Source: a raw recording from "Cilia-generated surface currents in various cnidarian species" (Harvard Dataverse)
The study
Live cnidarians of many groups (corals, anemones, corallimorpharians, zoanthids, octocorals, hydrozoans, jellyfish and others) were filmed after fluorescent beads were applied, to trace any water movement along the body surface and compare species. There are usually three specimens or colonies per species; no treatments or controls are recorded.

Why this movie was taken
It is one of the survey recordings, of live Menella sp. colony #3, a gorgonian octocoral whose branches bear retractile eight-tentacled polyps. A concentrated suspension of 63-75 µm beads was applied; when is not recorded. Magnified colour video under red fluorescence lighting: beads are bright dots, clumps or clouds, and discs when out of focus, and glow makes them look larger. Cilia are not labelled and no tissue stain is recorded. The excerpt runs from 40.0 to 89.9 s of a 195 s video, chosen for a steady view: 300 frames, 0.1668 s apart (one in 5 kept), dark margins cropped. Pixel size and orientation are unknown; a round black border is the edge of the optics. Beads can also move by sinking, leftover flow or the animal's own movements, or stick in mucus; whole-view shifts and focus or brightness changes can come from the camera or operator.

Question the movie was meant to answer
Do beads on or near the colony's surface move or stay in place, and if they move, where, in what direction and how fast?

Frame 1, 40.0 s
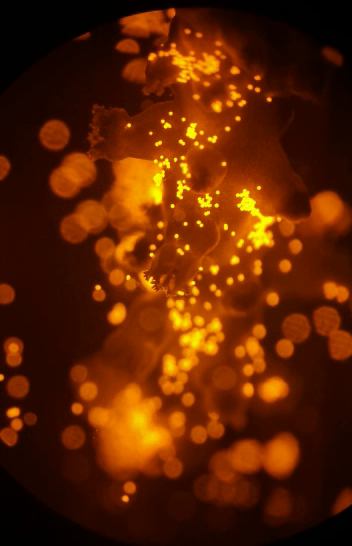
This is a branch of a Menella colony, a gorgonian in which many small polyps share a common tissue, the coenenchyme, stiffened by calcareous sclerites and linked by internal canals. Each polyp normally extends eight pinnule-fringed tentacles to catch particles, and can contract and withdraw into the coenenchyme. In octocorals generally, beating cilia in the siphonoglyph drive water through the pharynx, while ciliated epithelium and mucus can move particles over surfaces. Whether Menella's outer surface drives such a flow is what the beads test.

The colony now has several blunt projections standing out from the branch, two or three ending in ragged, finely toothed rims. These are probably partly expanded polyps with short or folded tentacles, though toothed calyx margins are possible; no full eight-armed crown is spread. Beads lie singly and in clumps across the tissue, densest on the branch between projections, suggesting that they have settled or been caught in mucus. Other beads appear as broad discs because they lie above or below the focal plane, so they cannot be assigned to the surface.

One frame cannot separate resting beads from carried ones. Ciliary transport would predict sustained bead movement along the tissue, relative to the tissue itself; adhesion would leave the clumps fixed to it.

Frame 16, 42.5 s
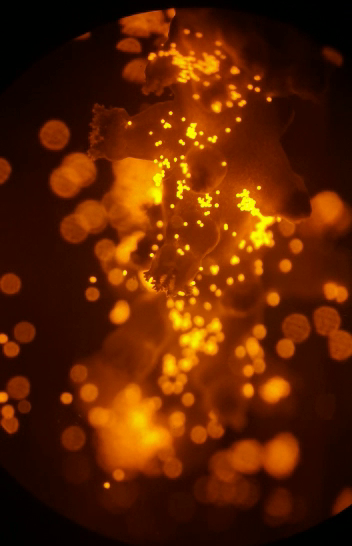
The colony is not wholly still: one polyp probably contracts at once. Beside the lower toothed polyp, the lobed edge of a dark, out-of-focus projection, probably another polyp, pulls back by about a bead's width within roughly the first second and then stays put. That is too abrupt for slow filling, so muscle is the likelier cause. The toothed rims neither open nor withdraw.

Most beads and clumps on the coenenchyme and polyp walls keep their places for 2.5 s, which favours settling or mucus adhesion. One bead on the upper side polyp's wall is an exception, creeping about half its diameter toward the wall's edge.

Beside the lower branch, several small, nearly focused beads drift steadily away from the colony and along it toward the sharply seen polyps. The one farthest down covers about four of its own apparent diameters. Some strongly defocused beads drift toward the branch instead, while others stay put. A faint disc near the other flank also moves outward. With most tissue fixed, camera movement cannot explain this, and opposing paths argue against simple sinking.

The water is therefore probably circulating, with flow that differs by depth. Leftover stirring or convection could drive it, as could polyp cilia; the frames show no source at the tissue.

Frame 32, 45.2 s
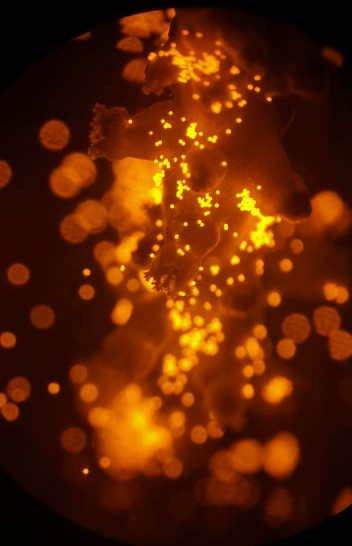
The water beside the lower branch keeps flowing while most of the colony stays still, and it slows toward the tissue. The nearly focused bead farthest down travels about four of its own apparent diameters along the branch and away from it. Beads closer to the toothed polyp go the same way but cover less than half that distance; the sharp one nearest its rim moves only about one diameter. Judged by bead size, the fastest moves at roughly 0.15 mm/s.

The steady pace suggests persistent circulation rather than polyp twitches. Slowing near the tissue is what viscous drag on a passive surface would produce. Strong cilia should instead stir the layer just off the epithelium, though these beads may lie at different depths.

The defocused beads drifting toward the branch also move along it, so the layers oppose each other only sideways. On the other flank most beads creep by less than half a width.

Low on the branch, the edge of a polyp tip begins to cover a blurred bead that holds its place, so that tip is probably extending slowly. Most beads on the coenenchyme still hold their places, but the one on the upper side polyp's wall creeps on by part of its width. Adhesion or settling remains likelier than general surface transport.

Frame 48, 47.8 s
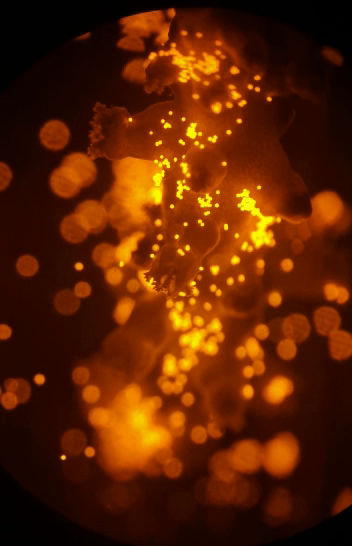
The water beside the colony keeps circulating at the same pace, and its sideways flow changes with depth. Taking blur as a rough guide to depth, the sharpest drifting bead runs about four to five of its own apparent diameters outward and along the branch. Moderately blurred beads go outward more slowly, blurrier ones move almost purely along the branch, and the broadest moving disc heads toward the colony about as fast as the sharpest leaves it. Such a graded reversal fits a sheared or overturning current better than a jet from one polyp. Another faint disc appears from behind a bead group and streams outward past the other flank, so moving water borders both sides. Convection or residual flow is the likelier driver, though distant polyp cilia are not excluded.

Near the toothed polyp, beads almost as sharp as the fastest one still lag, so depth alone probably does not explain the slowing near tissue. Two blurred beads at the lower branch's edge shift inward by less than a bead's width, too little to show surface transport.

The lower polyp tip hides about a quarter of the resting bead behind it, which fits slow extension. Most beads on the focused coenenchyme stay put, while the bead on the upper side polyp's wall keeps creeping toward its edge.

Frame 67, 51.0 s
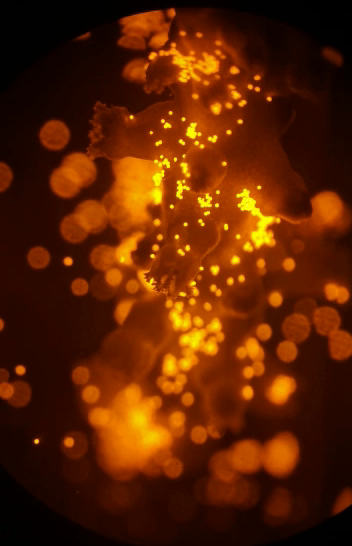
The water keeps circulating past the colony, and its opposing streams now cross in view. The sharpest drifting bead covers between five and six of its own apparent diameters in 3.2 s, holding its earlier pace outward and along the branch. A broad, defocused disc goes the other way at least as fast, passing a nearly stationary bead and fading as it overlaps the branch edge near the toothed polyp. On the other flank, a faint disc keeps streaming outward across resting ones.

That inward path could suggest feeding, but the disc is so blurred that it probably passes at another depth, and no bead is seen captured. The toothed polyp's rim does not open, close or bend toward it. Some broad discs well away from the tissue barely shift while others stream past; they have probably settled on the dish, so lack of movement alone does not prove mucus adhesion.

The colony is slowly active. The lower polyp tip now covers well over a third of the resting bead behind it, and the bead on the upper side polyp's wall moves another half diameter or so toward its edge. Most other focused surface beads stay in place. Residual flow or convection still explains the fast stream better than surface transport.

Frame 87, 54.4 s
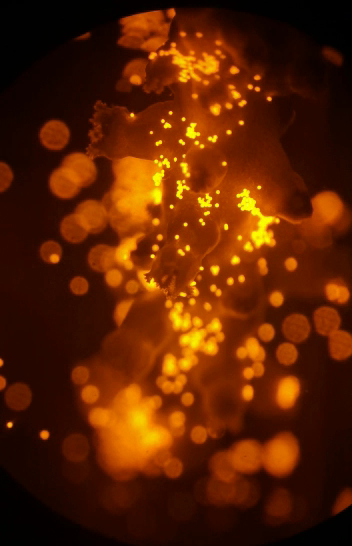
Water keeps circulating past the colony, and its streams pass each other at different depths. Outside the lowest sharply seen toothed polyp, a small, fairly focused bead moves outward across a broad, defocused disc drifting toward the colony. The sharpest bead again covers between five and six of its own diameters outward and along the branch, so the flow shows no clear decay, and convection gains a little over leftover stirring.

A blurred bead emerges beside the uppermost polyp and drifts outward but down the branch, opposite to the lower beads. Its blur suggests that it passed behind the polyp rather than being expelled. On the other flank, faint discs stream outward, and one blurred clump shifts outward by less than its own width while turning, as a loose clump would in sheared water.

Closer in, the sharp bead that had been creeping past the lower toothed polyp curves toward the dark, defocused projection beside it, at only about 20 µm/s. A small eddy, polyp cilia or both could bend its path.

The lower polyp tip now hides about two-thirds of the resting bead behind it, so its slow extension continues. The toothed rims do not withdraw, and most focused beads on the coenenchyme stay put.

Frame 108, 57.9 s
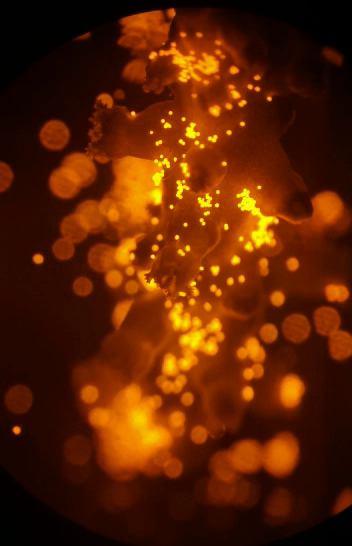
The water beside the colony keeps circulating, and the toothed polyps act as obstacles in it. The bead that emerged beside the uppermost polyp continues outward and down the branch, with a larger, blurrier disc ahead of it. That disc reaches the next polyp down, whose toothed rim cuts across it as a dark outline, so it is passing behind the rim rather than being caught. Another blurred disc appears from behind the same polyp's lower edge, as expected if this stream runs behind the colony. The rim does not bend or close in response.

Farther down, the two crossing beads have separated, the sharper moving outward and the blurrier toward the branch. The fastest bead leaves view, while a follower travels outward about three of its own diameters. This is slower than the lead bead, but a different bead, so it does not show decay.

Near the lower toothed polyp, the slow bead that curved inward now reaches the edge of the dark projection, blurring as it goes and so probably changing depth. A neighbouring blurred bead moves the other way, down past the rim. Opposite paths so close together fit a small vortex, passive or ciliary.

The lower tip has nearly covered its resting bead. Most beads on the focused coenenchyme remain in place.

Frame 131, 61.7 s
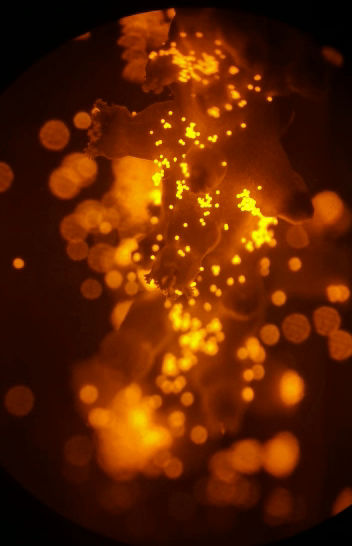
The toothed polyps are not intercepting the upper stream, but one slow bead stops beside another polyp. The blurred disc outlined by the upper side polyp's rim continues outward and down and emerges clear on the far side. A smaller disc follows nearly the same path and is now partly hidden by the rim. Neither pauses or turns inward, as capture or a feeding current would require, and the polyp neither bends nor closes. From beneath the same polyp, a third disc slides outward over resting discs, supporting flow behind the colony.

By contrast, the bead that curved in past the lower toothed polyp moves about one more diameter, to the side of the dark, defocused projection, and almost halts. It could be lodged or slowed in mucus; no mouth or tentacle is resolved, so capture is not shown.

On the other flank, a faint disc emerges from behind the branch beside the large bead clump, and several blurred beads creep outward by less than a bead's width.

The bead on the upper side polyp's wall has reached the wall's upper edge and dims, probably passing round it. Farther down, sharp beads still leave the colony while blurred ones approach it. Most focused beads on the coenenchyme stay put, so ambient circulation still best explains the fast flow, although its source remains unseen.

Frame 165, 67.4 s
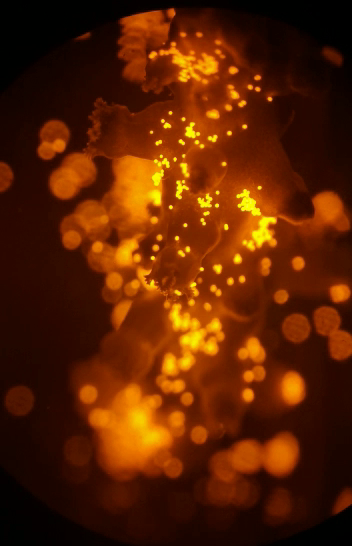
The water behind the upper side polyp keeps following a steady path, and the polyp lets it pass. The small disc that its toothed rim was hiding emerges on schedule and trails the first disc outward and down past a resting one, at roughly 0.15 mm/s if in-focus beads set the scale. Two beads tracing one route fit a persistent ambient current, not pulses from polyp contraction, and neither is drawn in.

Below that polyp, another disc appears from behind the large clump and drifts down and outward, while two blurrier discs slide toward the branch, so the counterflow persists.

On the other flank, a faint disc passes outward behind a side polyp. A few nearby blurred beads creep outward by a fraction of their width while most sharp coenenchyme beads stay put. One small bead at the coenenchyme edge creeps about half a diameter toward the large clump. Weak ambient drag on loose mucus explains this as well as ciliary transport.

The upper polyp facing the viewer is probably expanding. A bright bead pair at its lower edge moves half a diameter outward, a bead at its side fades almost from view as tissue covers it, and a faint one appears within the ring. The bead beside the dark lower polyp stays where it stopped. No toothed rim withdraws.

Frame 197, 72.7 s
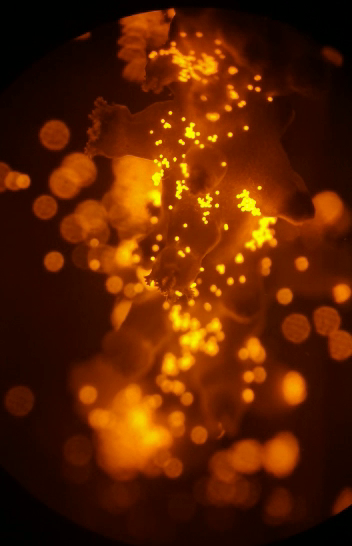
The upper side stream continues past the polyps at a steady pace, and its speed depends on distance from the colony. The pair of discs beyond the upper side polyp moves outward and down together, the smaller turning slightly around the larger, as expected of neighbours at slightly different depths in sheared water. Nearer the branch, two discs follow a similar slope at a little over half that pace, one emerging from behind resting discs. Closer still, two small discs slip mostly down along the branch, and those beside the lower toothed polyp barely move.

Slowing toward the tissue again fits a passive boundary rather than a cilia-driven surface, although depth could contribute. A faint disc there still slides toward the branch, probably in the return layer.

On the other flank, several beads creep outward by a fraction of their width, including fairly sharp ones at the coenenchyme edge, where the small bead creeping toward the large clump merges with it. Loose mucus tugged by the water, or slow ciliary transport, could explain this.

The upper polyp facing the viewer still spreads: the bright pair below it moves another half diameter outward. That radial pattern is what a polyp filling with fluid would give, and water drag would not. Most focused surface beads elsewhere hold their places, and no rim withdraws.

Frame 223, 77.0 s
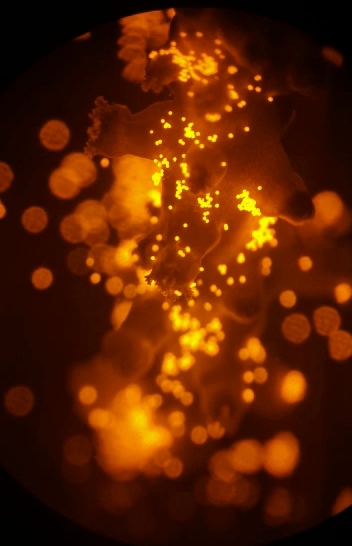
Two polyps contract within about two seconds while the water flows past unchanged. Low on the branch, the polyp tip that had been covering a resting bead pulls back between 75.0 and 76.0 s. The bead reappears in its old place, divided by the dark, finger-like lobes of the retreating edge, probably tentacles or teeth. The bead stays still and the tissue moves, so this is muscle action rather than capture.

The upper polyp facing the viewer follows. Its bead ring is at its widest until about 76.7 s; by 77.0 s the bright pair has started inward. One blurred bead inside the ring fades while another, beside the side polyp, comes back into view. Both are visible together before this, so it is not one bead travelling: folds or tentacles are covering one and exposing the other.

Both polyps share the coenenchyme, but two events cannot show that one triggered the other. The toothed rims do not join in.

The stream continues outward and down past the upper side polyp. A smaller, sharper bead slides whole from behind its lower edge, probably running closer behind it than the earlier discs. The paired discs leave view, and beads nearer the branch follow at about half their pace or less. On the other flank, loose beads creep outward by less than their width.

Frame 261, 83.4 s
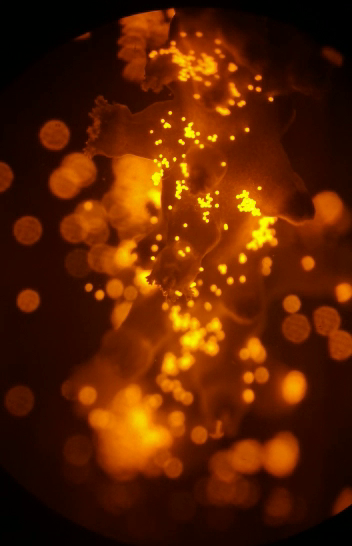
The upper polyp facing the viewer completes a quick contraction. Within about 1.2 s of 77.0 s, the bright pair below its dark centre moves some two bead diameters up and across, at up to about 0.15 mm/s, and beads on the other sides of the ring move inward together. The bead on its side-polyp flank goes about one diameter inward, while beads just outside the ring hold still. Convergence on one polyp shows muscle carrying adhering beads, not a one-way surface current. Whether the mouth opened cannot be seen. After about 79 s the ring hardly moves.

The lower polyp tip, by contrast, creeps out again. Its edge gradually hides nearly half of the resting bead, leaving a forked remnant between dark lobes. Slow advance is what refilling after a contraction would look like, since polyps shorten by muscle and extend by fluid pressure.

The ambient stream continues unchanged through all this, so polyp contraction is not its driver. The bead from behind the upper side polyp travels outward and down about five of its own diameters, while the two innermost beads move more slowly and almost straight down the branch.

Loose beads on the other flank creep by a fraction of their width.

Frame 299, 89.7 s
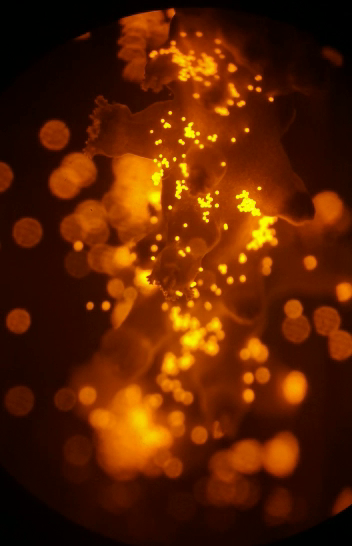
The water keeps circulating past the colony, and close to the tissue its path now bends. The bead that came from behind the upper side polyp travels about four of its own diameters, mostly down and slightly outward. The two innermost beads cover only about one to two diameters and drift apart: one goes straight down the branch while its neighbour nearer the tissue turns toward it. Retarded, diverging flow like this fits an eddy around the projecting polyps. An inhalant polyp current could also bend a path inward, but no bead reaches a mouth.

A faint, broad disc creeps across the lower toothed polyp toward the other flank, apparently in front of it, without the rim reacting. At the lower polyp tip, the dark lobes shift over the resting bead and hide slightly more of it, so the tip is still adjusting after its contraction.

The upper polyp's beads move by less than half a diameter, so that polyp stays partly contracted. The bead beside the dark projection near the lower toothed polyp has stayed there since about 62 s, lodged but not seen to be swallowed.

Most focused surface beads remain in place after 50 s. Slow creep on the other flank continues, but nothing separates cilia from mucus drag.

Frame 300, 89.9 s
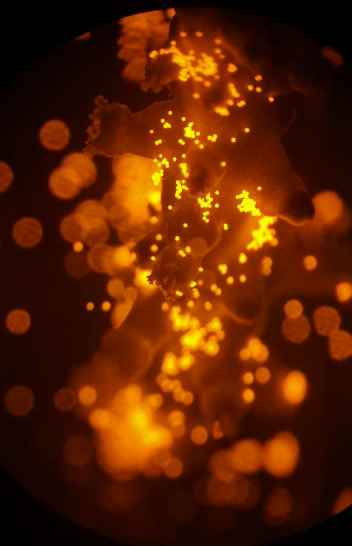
The colony does not visibly change in this last sixth of a second: no polyp rim opens, bends or withdraws, and beads on the focused coenenchyme keep their places. The ambient stream is probably still running, but at its earlier pace a bead would cover only about a tenth of its own diameter. The shift of one small bead beside the branch, slightly down along it, is about that size and too close to frame-to-frame flicker to count as new evidence.

The stillness does argue against a fast twitch or sudden ejection of water at this moment, but it cannot test slow mucus creep or weak ciliary transport. The reading from the longer intervals stands: water circulates around polyps that mostly change slowly and occasionally contract, most surface beads are probably settled or mucus-bound, and neither the source of the flow nor the creep on the other flank is resolved.

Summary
A Menella branch carries polyps joined by coenenchyme and stands in moving water. From 40.0 to 89.9 s, beads beside it streamed past at up to roughly 0.15 mm/s, judged by bead size, with opposing layers at different depths and slower flow near tissue. Faint discs streamed outward on the other flank too. Convection or residual stirring probably drove this, although polyp cilia are not excluded.

Most focused beads held their places, probably settled or mucus-bound, but a minority crept. One crossed the upper side polyp's wall to its edge between 40.0 and 61.7 s and then disappeared. Three moved about three diameters over the coenenchyme, toward the other flank and down the branch. One slow bead curved past the lower toothed polyp and stopped beside a dark projection, probably a polyp, at about 62 s; swallowing was not seen.

The polyps were active. That dark projection pulled back in the first second. A lower polyp tip slowly covered a resting bead, withdrew between 75.0 and 76.0 s, then advanced again. The upper viewer-facing polyp spread for about 37 s and contracted within 1.2 s of 77.0 s. The upper side polyp's toothed rim widened slightly.

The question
Partly answered. Most beads on the focused surface stay in place: of 47 followed throughout, 44 moved less than about one diameter in 50 s. Nearby water moves clearly, outward from the branch with components along it in either direction, at up to about 0.15 mm/s; 42.5-54.4 and 67.4-89.7 s show this best. A few beads on or close to the tissue creep at roughly 3-15 µm/s, mainly toward the other flank or across the side polyp's wall, and the bead beside the toothed polyp moved at about 20-35 µm/s. Beads around the viewer-facing polyp moved with the polyp itself. The movie cannot say whether cilia, mucus drag or water carries the others. Two sibling colonies in the survey also show mostly fixed beads with a few creeping and faster water outside. Without a pixel scale, depth or a dead-tissue control, speeds are approximate and the flow's source is unknown.

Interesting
First, the polyps extend slowly and contract quickly, and two contracted about two seconds apart. Hydrostatic filling followed by muscle contraction would fit; another colony in the survey also shows a polyp withdrawing quickly. I am fairly sure of the movements, unsure whether they are linked. Filming many polyps for longer, with and without a muscle relaxant, would test for coordination through the coenenchyme.

Second, the bead that curved in beside the lower toothed polyp passed close to another moving the opposite way. In the stony coral Porites, cilia make vortices 200-500 µm across (PMC7200650), about this size, but an eddy behind a projecting polyp would look similar. Confidence is high for the path, low for the cause. Arresting the cilia in still water would separate them.

Third, slow transport may be local: some surface beads creep while close neighbours stay, and the clump near the other flank gained a bead and split between 61.7 and 77.0 s. Ciliated tracts, looser mucus or water drag could each do this. Mucus labelling with tracking against fixed sclerites would help.

